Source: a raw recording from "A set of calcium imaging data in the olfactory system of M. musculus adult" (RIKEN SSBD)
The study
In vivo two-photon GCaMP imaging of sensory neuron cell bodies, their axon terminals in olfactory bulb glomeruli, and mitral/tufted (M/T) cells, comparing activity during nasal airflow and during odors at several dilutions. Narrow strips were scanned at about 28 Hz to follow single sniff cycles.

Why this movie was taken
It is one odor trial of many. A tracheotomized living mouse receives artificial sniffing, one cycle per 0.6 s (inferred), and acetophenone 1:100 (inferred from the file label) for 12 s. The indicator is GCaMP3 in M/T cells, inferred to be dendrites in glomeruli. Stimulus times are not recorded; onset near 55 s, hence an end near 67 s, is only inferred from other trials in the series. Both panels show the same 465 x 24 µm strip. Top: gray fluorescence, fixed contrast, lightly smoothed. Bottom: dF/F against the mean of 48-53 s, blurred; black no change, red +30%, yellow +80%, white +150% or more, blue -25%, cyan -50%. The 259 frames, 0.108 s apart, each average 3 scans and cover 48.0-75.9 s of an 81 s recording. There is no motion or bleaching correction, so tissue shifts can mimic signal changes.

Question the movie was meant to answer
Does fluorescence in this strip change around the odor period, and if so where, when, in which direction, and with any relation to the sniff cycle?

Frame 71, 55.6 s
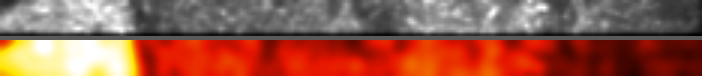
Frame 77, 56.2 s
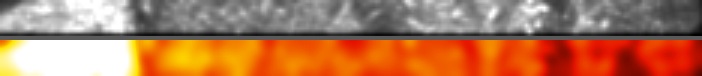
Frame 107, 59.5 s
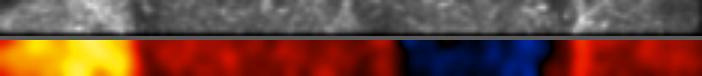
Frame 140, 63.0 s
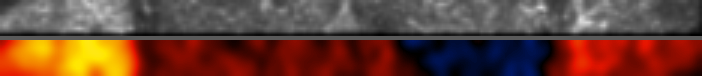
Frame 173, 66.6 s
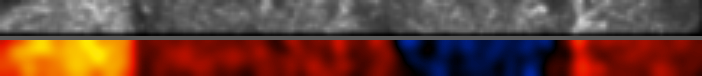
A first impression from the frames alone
The glomerulus that follows airflow best gives a brief odor burst, then turns negative and loses its airflow rhythm. Before odor these tufts pulse by about 4-6% every 0.6 s. They then reach about 65-95% at 55.9 s, fall steeply, cross baseline near 57.4 s and settle about 8% low while both neighbours stay positive. The airflow ripple shrinks to less than half and returns from about 70 s, with the mean reaching reference near 73 s. Calcium clearance alone would stop at baseline, so tonic or airflow-driven activity is probably removed. Possible causes are lateral or intraglomerular GABA, presynaptic inhibition of the axon terminals, receptor-level antagonism by acetophenone, or depolarization block of the sensory axons after a strong first inhalation. The last two would reduce input without any bulb inhibition, and the notes do not consider them.

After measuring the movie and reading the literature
Airflow-tuned glomerulus bursts, then goes quiet during odor
In four of four recordings of one spot in one mouse's olfactory bulb, the cluster of nerve endings that best follows clean airflow answered strong acetophenone for three or four sniffs, then fell below its resting level with a weaker airflow rhythm until roughly 4-5 seconds after the odor seems to end; the cause was not tested.

What could not be tested comes first: with no terminal imaging, drug, dilution or clean-air trial available, the cause is open. What is seen is one glomerulus-sized patch, in four of four trials of one field and one odor.

Mitral/tufted tufts right of the dark gap carry the strongest clean-air rhythm in the strip: 4.5-6.1% every 0.60 s, against at most 3.5% elsewhere. Odor raises them 82-86% on the colour scale, in three or more shrinking sniff peaks. They cross their reference at 57.3-57.8 s and stay 8-10% low while every neighbour remains positive. Pre-odor windows never stray below -2.1%. After motion correction the dip and ripple loss are unchanged, and all nine sub-blocks show both in every trial. Frame averaging, blur or the excerpt could not create this, though the unknown offset alters absolute sizes, and depth shifts were not measured directly.

Two measurements go against the first reading. Neighbours pulse in antiphase during odor, so leaked light cancels part of the rhythm. Raw ripple falls to 40-46%; a bounded correction leaves 44-55%, and stronger subtraction as much as 87%. The loss persists just after odor, at 23-53% of before, but the right edge still pulses weakly then in two trials. 'Reduced, probably by half' is as far as this goes. Also, the strongest neighbour ends 6.5-11.2% low after its own response, so falling below reference after odor is not special; doing so during odor is.

The reader's inference that ongoing, airflow-supported activity is removed is supported by mean and rhythm reaching half recovery within about one second of each other, 69.5-70.7 s. Pure antagonism does not fit the burst. Block after one inhalation does not fit the graded decline. Lateral inhibition by the strongest neighbour is less likely, since that neighbour is nearly silent by 68.1 s. I favour declining sensory input at about 45%, with feedback inhibition inside the glomerulus the main rival at 27%. Against my preference, terminal calcium is reported to be mostly tonic (PMC8369031), and this patch is not the earliest to respond.

The nearest paper opened, PMC8059884, already reports biphasic glomeruli, weaker inhalation coupling at high concentration and suppression with reduced glutamate. What remains is one repeatable example in which burst, dip, weakened airflow rhythm and joint recovery occur together. The likely source paper could not be opened, and the file label suggests it uses these trials, so this may already be plotted there. It is a new case of a known kind, worth checking with sensory-terminal imaging and a dilution series.

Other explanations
1. Intraglomerular feedback (periglomerular GABA on M/T or external tufted cells; GABA-B/D2 on terminals). For: D bursts first; slow recovery suits GABA-B. Against: must be sustained for 12 s by residual input. About 27%.
2. Lateral inhibition from A, E, F. For: active throughout. Against: no rebound in D when A stops, and D is flat while A declines. Slow inhibition not excluded. About 14%.
3. Pure receptor antagonism of the airflow response. Against: large excitatory burst first in 4 of 4. About 4%.
4. Intrinsic afterhyperpolarisation or calcium undershoot. For: A undershoots by a similar amount after odor (6.5-11.2%). Against: D's starts during odor and its ripple falls too. About 7%.
5. Artefact. Motion, reference choice, saturation, duplicates and bleaching contradicted. Neuropil leak hides some of the dip and exaggerates the ripple loss. About 3% for the dip.
6. Altered airflow during odor: neighbours pulse at 0.6 s throughout, so sniffing continued; a small amplitude change was not measurable and could reduce the ripple in part.

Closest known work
Nearest opened: PMC8059884 (passages), glutamate and calcium on M/T tufts. Same: biphasic excitation-suppression (26/748 glomerulus-odor pairs, glutamate), lower inhalation coupling at higher concentration, suppression with reduced glutamate; adaptation, receptor inhibition and reduced external tufted drive are named as causes. Left as new: in one glomerulus, the dip, the weakened clean-air rhythm and their joint recovery seen together in 4 of 4 trials; I did not find this in the passages read.
PMC8369031 (passages), review: brief sensory firing at high odor, mostly tonic terminal calcium.
PMC7198493 (passages): silencing after odor or mechanical stimulation in neurons lacking OMP.
PMC4585128 (passages): habituation after 30 s odor, attributed to reduced peripheral input; recovery in minutes, not seconds.
PMC6597857 (passages): M/T suppression by inhalation, including clean air.
PMC13116878 (passages): airflow supports basal glomerular activity.
PMC7335155 (passages): antagonism in mixtures. PMC4219419 (passages): rapid adaptation of tufted cells. PMC5890244 (passages): early burst then divergence for the strongest ligand. 
Not opened: PMC6474342. PMC10957668: no matching passage.

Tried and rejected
Failed scripts: a check (missing module) and a check (format error), both redone.
Claim dropped: an odor-driven phase advance in D. Residual ripple is 0.14-0.18 cycle ahead of the pre-odor phase, but gap subtraction shrinks the advance to 0.02-0.13.
Claim narrowed: ripple falling to less than half, because of antiphase neuropil leakage.
Claim narrowed: the deeper level just after odor is probably unmasking of leaked light, but a real further drop is not excluded, since the correction assumes D itself stays constant.
Raw-data handling: averaging 3 scans (0.108 s) attenuates a 0.6 s ripple by about 5%, equally in all epochs (calculation), and cannot make a dip. Blur and offset affect absolute percentages, not sign. The 48-75.9 s excerpt leaves 7 s of baseline and cuts off late recovery. No projection over depth was made. I did not check for depth (z) shifts directly; only in-plane shifts.

